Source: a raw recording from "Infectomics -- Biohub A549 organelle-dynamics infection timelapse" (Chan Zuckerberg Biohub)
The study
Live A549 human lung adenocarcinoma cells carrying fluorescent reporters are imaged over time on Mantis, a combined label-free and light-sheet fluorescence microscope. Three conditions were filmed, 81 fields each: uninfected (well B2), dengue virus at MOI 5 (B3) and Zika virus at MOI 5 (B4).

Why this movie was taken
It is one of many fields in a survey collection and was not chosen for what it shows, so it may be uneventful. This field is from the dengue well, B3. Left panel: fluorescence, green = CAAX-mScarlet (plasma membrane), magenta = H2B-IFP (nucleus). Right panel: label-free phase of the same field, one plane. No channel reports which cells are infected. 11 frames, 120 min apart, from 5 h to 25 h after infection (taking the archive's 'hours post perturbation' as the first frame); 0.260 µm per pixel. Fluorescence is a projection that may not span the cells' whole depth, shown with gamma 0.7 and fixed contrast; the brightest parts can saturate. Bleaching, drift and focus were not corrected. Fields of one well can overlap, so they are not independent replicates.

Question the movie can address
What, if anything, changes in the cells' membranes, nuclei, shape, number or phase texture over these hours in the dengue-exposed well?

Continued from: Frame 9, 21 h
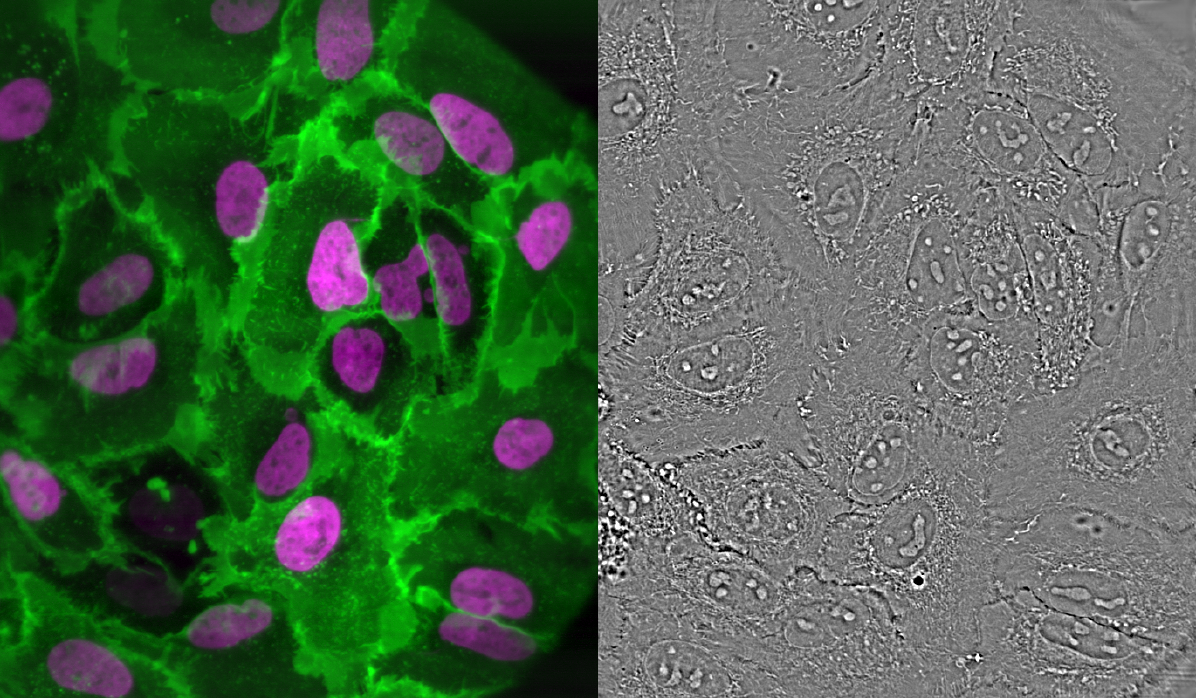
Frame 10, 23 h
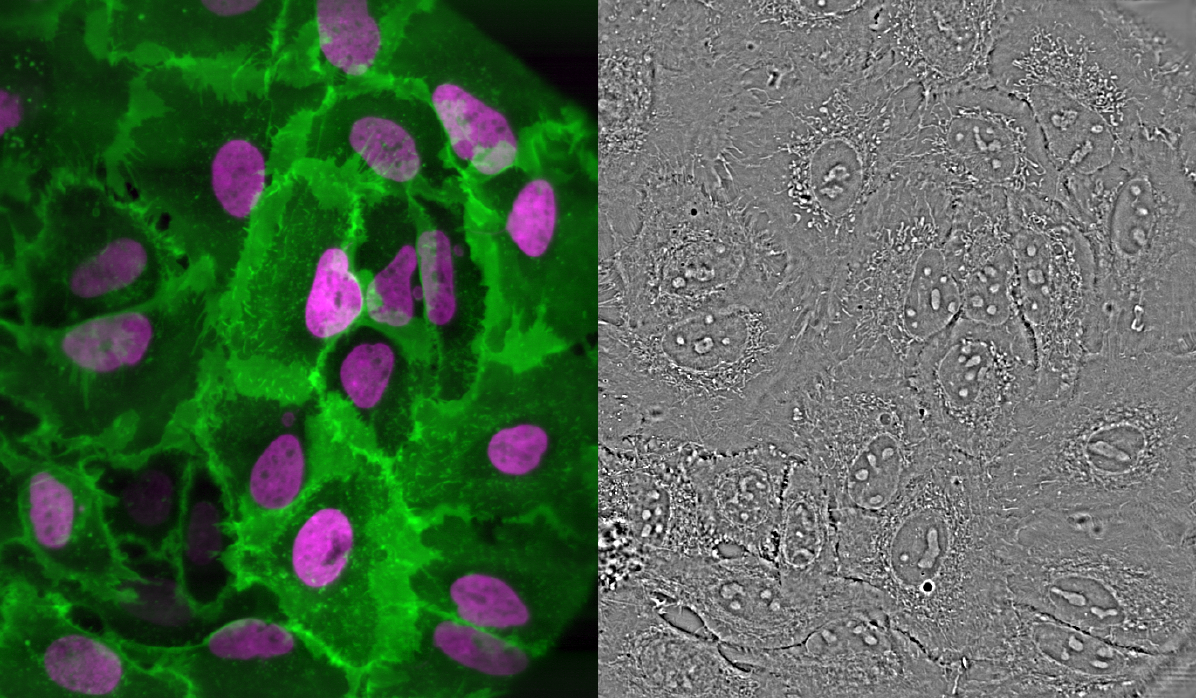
One of the two weakly labelled cells at the lower left has probably divided. At 21 h it had one broad nucleus with several nucleoli; now two smaller nuclei lie there, separated by a CAAX-rich border, with nucleoli already visible, while its weakly labelled neighbour keeps its single nucleus. Mitosis itself fell between frames, so a nucleus migrating in remains possible. The CAAX-bright perinuclear clusters have also dispersed, as endosomal or Golgi membranes often do in mitosis. Lens-shaped openings nearby probably mark margins pulled back during rounding and not yet respread.

The suspected micronuclei persist. The body above the lower nucleus is now clearly separate and keeps only a short tail of its H2B thread, as if its bridge has broken or thinned beyond detection. Both small bodies beside the 15 h mitosis's daughters remain. The armed nucleus has filled out into a wedge, so its arm was at least partly deformable.

Neighbours' lamellae now overlap more of several nuclei, showing continued crawling. The coarse vesicles at the left edge remain local. Division at this stage argues against a sheet-wide cell-cycle block, but infection remains unreadable.

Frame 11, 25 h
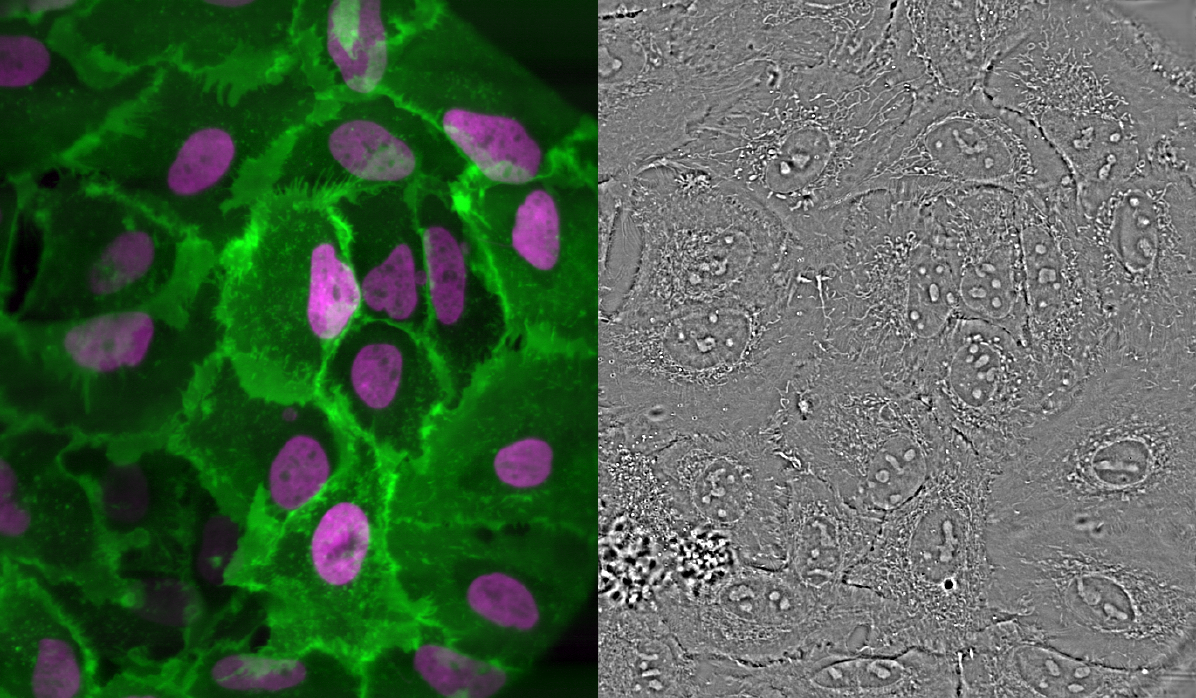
The sheet is still remodelling its contacts, with one local sign of possible injury. The coarse vesicles at the left edge now form two rounded, refractile clumps roughly 15 µm across, one lying well inside the field. They lack matching CAAX-bright outlines or distinct condensed H2B, so they are probably debris or a dying cell lying above the projected depth, though a heavily vacuolated cell remains possible. Nothing in this field ties them to dengue. The neighbouring cell's nucleus has moved to the field's edge.

The presumed daughters beside the clumps have moved apart and the nearby lens-shaped openings have largely closed, which supports division and respreading. A slit opens between cells farther left.

The chromatin left outside the nuclei has not been taken back. The body above the lower nucleus persists, and both spheres beside the 15 h mitosis's daughters are still distinct, each about 3 µm across, one between the sister nuclei and one against the rod-shaped one. Lasting for 8 h in interphase, they behave as micronuclei. One nucleus from the 9 h division still carries its broken-bridge stub.

By 25 h most cells remain attached, with intact nuclei and nucleoli, so this field shows no widespread cytopathic effect.

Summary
These A549 cells work as a motile epithelial sheet. Actin-driven lamellae spread and overlap, adhesions hold neighbours together, and dividing cells withdraw before respreading. At 5 h the sheet had several bare gaps. One cell retreated at 7 h and spread back at 9 h, and by 11 h most gaps had closed or shrunk beneath CAAX-rich lamellae. Cells kept crawling to 25 h, when a slit reopened at the left. Division continued: paired nuclei indicate mitoses before 7, 9, 17 and 23 h, rounded daughters were seen at the upper edge at 15 h, and a prometaphase cell caught at 15 h had become two interphase daughters by 17 h. Three of these divisions left chromatin behind. Sisters from the 9 h division stayed joined by an H2B thread from 11 to 15 h that had broken by 17 h, and both divisions completed inside the sheet by 17 h left small H2B bodies that lasted to 25 h. Other nuclei deformed against neighbours and recovered. Coarse vesicles at the left edge from 21 h became two refractile clumps by 25 h, the only local sign of possible injury.

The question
The movie answers partly. It describes what changed, but cannot attribute it to dengue. Membranes were continually remodelled without sheet-wide rounding. Most nuclei stayed intact with nucleoli; the lasting nuclear changes were bridges and micronuclei after division. Divisions added cells, but movement across the edges prevents a net count. Phase texture changed clearly only in the clumps at 21 to 25 h. Uninfected fields also show crawling, mitosis, lobed nuclei, small H2B bodies and, in one, a chromatin bridge, so none of these needs virus. Coarse clumps like those here were not seen in sampled frames of three uninfected fields, but recur in another dengue field from 11 h, with fragmented H2B there by 25 h, and a similar one appears in a Zika field at 25 h. With one well per condition and unequal cell density this is only a lead. This field shows no widespread cytopathic effect by 25 h, and without an infection marker it cannot separate resistance, low infection or silent replication.

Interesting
1. A chromatin bridge was followed from 11 h until it broke between 15 and 17 h, 8 to 10 h after its mitosis, leaving stubs. Engineered bridges in other human cells last about 10 h and break under actomyosin force [PMC7347108]. Two further divisions left micronucleus-like bodies from 17 to 25 h, one with an H2B thread to the sister. Confidence is high for the thread and bodies, moderate for their chromosomal origin. Scoring bridges and micronuclei in all wells, with lamin, centromere and cGAS staining, would test any link to infection or innate sensing.

2. Perinuclear organelles look more thread-like around several nuclei at 25 h than the granules at 5 h, although one nucleus already had threads at 5 h. These may be elongated mitochondria. Dengue effects are not a ready explanation, since it was reported to impair mitochondrial fusion in A549 [PMC4696832]. Confidence is low, since spreading or focus could do this. A mitochondrial dye with viral NS3 or dsRNA staining, compared with uninfected cells, would test it.

3. The refractile clumps lack matching CAAX outlines or condensed H2B. They could be a dying cell above the projection, debris or a heavily vacuolated cell. Confidence in any one is low. Counting them across all fields, with full-depth stacks, annexin V and viral antigen staining, would separate them and show whether they are enriched in the dengue well.

